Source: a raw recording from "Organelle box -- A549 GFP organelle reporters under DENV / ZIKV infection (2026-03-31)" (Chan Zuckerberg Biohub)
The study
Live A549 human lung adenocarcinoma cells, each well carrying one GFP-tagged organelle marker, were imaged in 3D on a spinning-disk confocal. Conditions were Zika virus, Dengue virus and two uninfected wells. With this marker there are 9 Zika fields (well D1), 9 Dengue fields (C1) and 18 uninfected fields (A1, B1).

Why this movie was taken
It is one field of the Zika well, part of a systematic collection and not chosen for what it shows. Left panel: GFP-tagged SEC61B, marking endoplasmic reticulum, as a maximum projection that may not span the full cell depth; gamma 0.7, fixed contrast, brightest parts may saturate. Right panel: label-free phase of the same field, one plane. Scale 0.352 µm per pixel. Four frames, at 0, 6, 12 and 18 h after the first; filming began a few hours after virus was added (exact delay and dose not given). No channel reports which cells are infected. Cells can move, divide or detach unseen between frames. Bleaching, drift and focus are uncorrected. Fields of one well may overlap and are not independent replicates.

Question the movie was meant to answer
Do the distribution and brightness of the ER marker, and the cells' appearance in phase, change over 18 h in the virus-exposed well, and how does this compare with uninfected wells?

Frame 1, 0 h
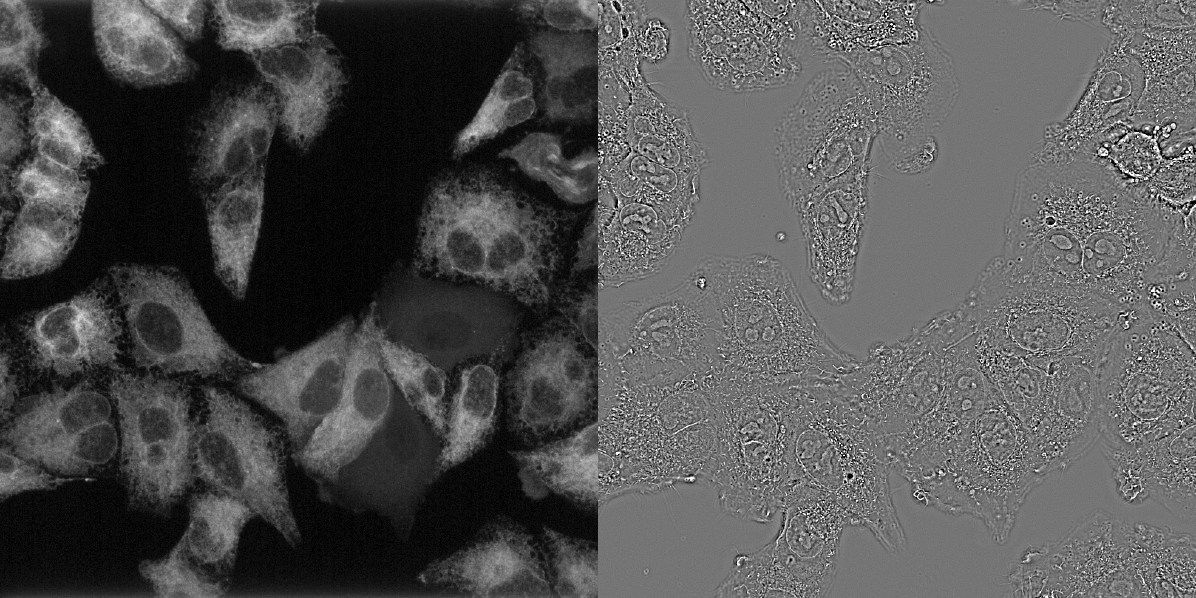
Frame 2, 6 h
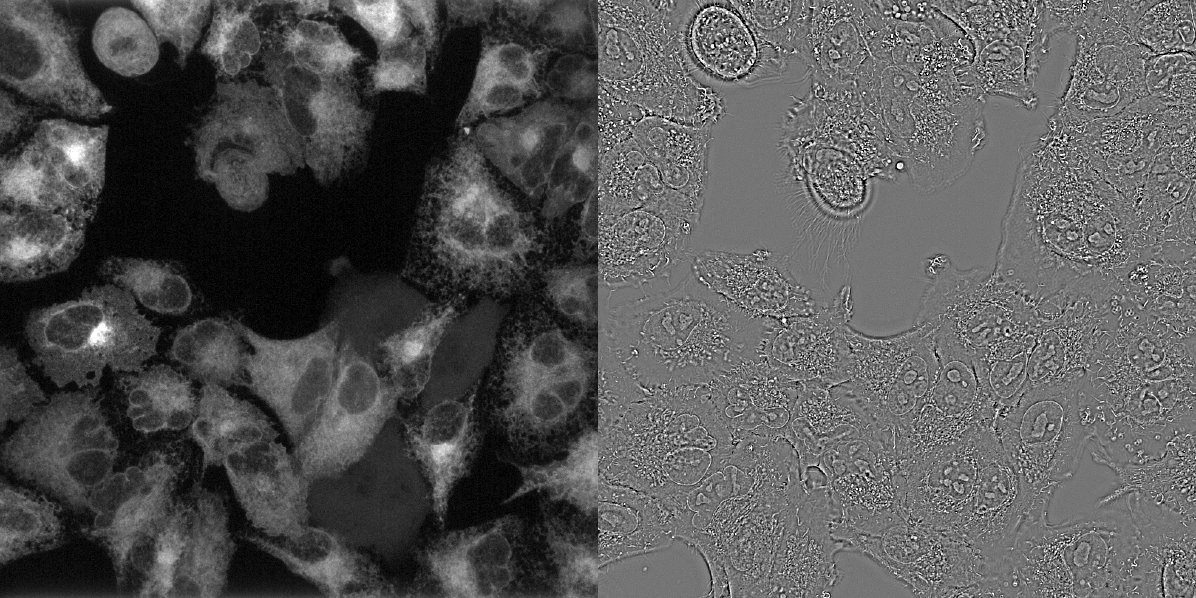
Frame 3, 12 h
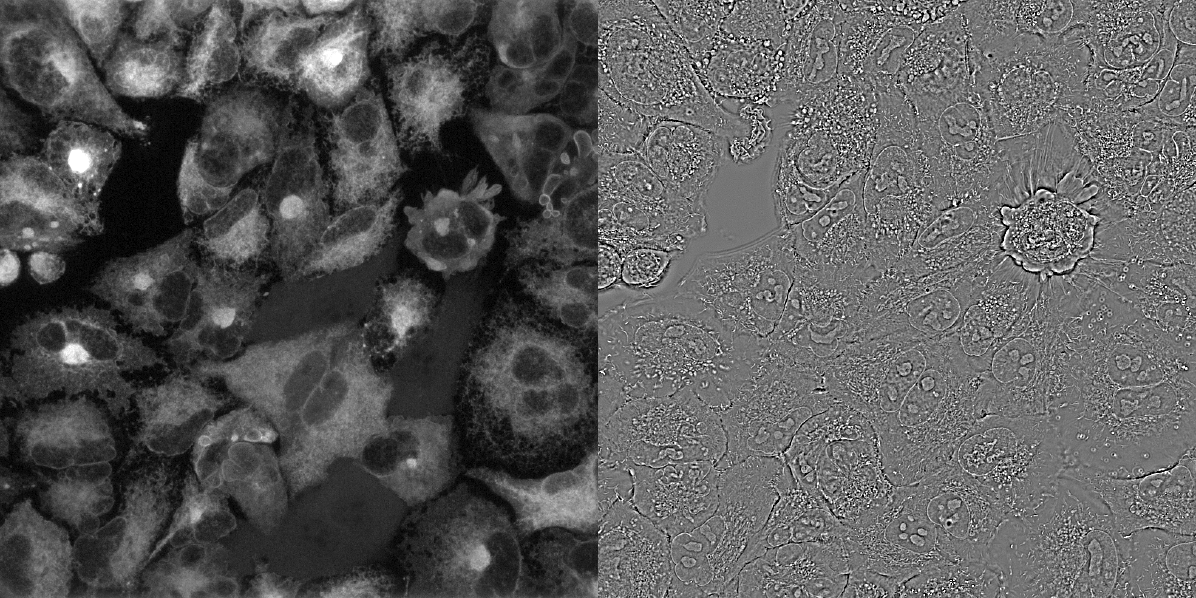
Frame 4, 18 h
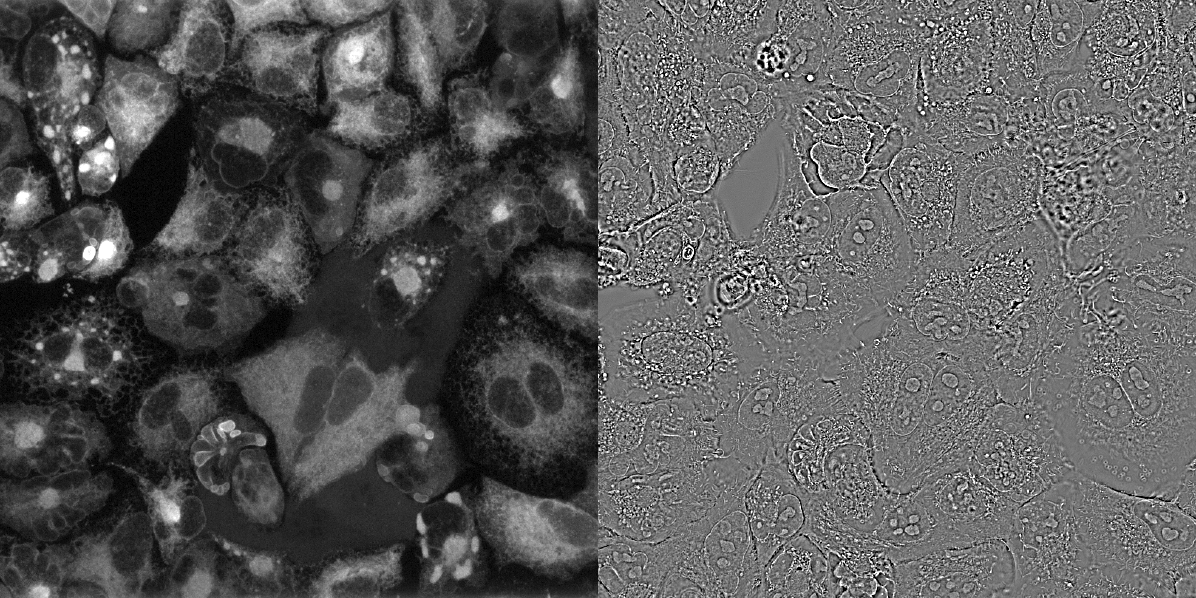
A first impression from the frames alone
Two neighbouring cells with ER bodies may have become one cell with several nuclear compartments. At 12 h two abutting cells each hold a compact SEC61B body, and a boundary is visible between their nuclear regions. At 18 h the same place holds one broad cell with continuous, moderately bright ER, several separate dark nuclear-sized compartments and one small body. No internal boundary is visible. Possible explanations are virus-associated cell fusion, regression of cytokinesis in a recently divided pair, or loss of one cell while the other, with a lobed nucleus, spread over its place. Fusion would be an unexpected fate for Zika-exposed A549 cells and would also let infected ER mix between cells. Identity across the 6 h gap is not certain.

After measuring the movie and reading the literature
Apparent cell merger is more likely cell loss
In one event in a Zika-exposed well, two touching cells seem to become one cell with several nuclei, but the amounts of cell and ER left, and a single folded nucleus, fit better with one cell being lost while another fills the space.

This rests on one event, and the decisive tests could not be run: there is no membrane, DNA or death marker, no access to the 3D stack, and nothing between 12 and 18 h. The cause of the change is therefore inferred.

What is seen is partly as the reader described. At 12 h two cells meet at a sharp phase seam, each with one main SEC61B body of 57 or 58 µm². At 18 h one broad cell is there, with no visible seam and a single main body of 23 µm². The several nuclear compartments look more like the lobes of one folded nucleus: they join in the ER image, and one ribbon nucleolus runs along them. Lobed nuclei also occur in both uninfected movies opened.

Merging should roughly add the two cells together. Instead, projected area falls to 0.64 of the pair (0.51-0.80 with jittered outlines) and total ER to 0.54 (0.46-0.64). Four reference objects followed over the same interval gave 1.00-1.23 and 0.85-1.45. The 18 h totals are close to those of one 12 h cell. Field brightness was steady, so bleaching does not explain the fall. All outlines are by hand. A maximum projection does not conserve signal, and rounding or overlap could hide some; a membrane running obliquely could also be hidden in the projection and the single phase plane, and the six-hour gap alone could make a loss look like a merger.

My best account, about 0.65, is that one cell was lost, probably by death, and another spread. A new refractile object with a thin ER rim at the left edge could be its remnant, but it holds little ER and its origin is unknown. Two rounded cells lay further left at 12 h, though much brighter.

Some measurements go against me. The 18 h nucleus, 191 µm², exceeds every single nucleus of the pair (92, 146 with the crescent profile, 133). The body would have shrunk to 0.4 of its size while the bodies of two control cells grew. A crescent nuclear profile at 12 h is not accounted for. Fusion thus stays possible at about 0.07.

No convincing merger was seen in five other movies, surveyed only by eye. The nearest paper opened, PMC8699624, already describes the ER compartment that indents the nucleus. PMC7349056 reports shrinkage and blebbing of Zika-infected A549, chiefly without RIG-I, and PMC10476378 flavivirus syncytia in other cells. The record has no paper. Nothing new is established.

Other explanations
1) Loss by migration, the object coming from elsewhere: about 0.17. For: same budget; two rounded cells lay to the left at 12 h. Against: those were brighter (mean linear 0.53 and 0.32 against 0.13), and no displaced body-bearing cell was recognised nearby at 18 h by eye. Not tracked frame to frame.
2) True cell fusion: about 0.07. For: no seam, continuous ER, and a nuclear area larger than either predecessor's. Against: total ER 0.54 and area 0.64 of the pair, one nucleolar ribbon, one small body. A fused cell that contracted, thickened or shed material could break the budget.
3) Regression of cytokinesis in a sister pair: about 0.05. For: one large cell at 0 h and two smaller cells at 6 h near this place, lineage not proven. Against: a clear seam and interphase nuclei at 12 h, and the same budget.
4) Two overlapped cells with an unseen membrane: about 0.06. For: projection and one phase plane. Against: budget of one cell, continuous nucleolus.

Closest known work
Nearest opened: PMC8699624 (passages). Zika gathers the ER into a large compartment beside the nucleus, which becomes concave and bean-like. Same: an ER body cupped by an indented nucleus. Differs: SNB19 cells, fixed; the passages read do not deal with loss of a neighbour.
PMC7349056 (opened, passages): Zika in A549; shrinkage and blebbing, with death chiefly in RIG-I knockout cells and wild type largely spared at low dose. Makes death possible, not the default.
PMC10476378 (opened, passages): a DENV3 isolate forms syncytia in U251 from three days and in C6/36. Differs in virus, cells and timing.
PMC6071280 (abstract only): Zika E or prME fuses insect cells, so Zika-driven fusion has precedent outside A549.
PMC7810754 (abstract only): neighbours spread beneath an extruding apoptotic cell.
Left as new: nothing established; only the untested possibility of fusion in Zika-exposed A549.

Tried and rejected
First segmentation used a wrong zoom factor, so its outlines missed the cells; numbers discarded and replaced by a check. Phase cross-correlation for drift gave implausible jumps in the phase panel and was not used; GFP shifts were 0-7 px. Automatic counts of refractile objects flagged ordinary texture (21-55 per frame) and were not used as a death rate. A failed overlay was repeated. My first draft gave the loss account by death 0.75 and leaned on the right-hand cell's nucleus; after checking, nuclear area and body size went against that identity, so it was lowered to 0.65.

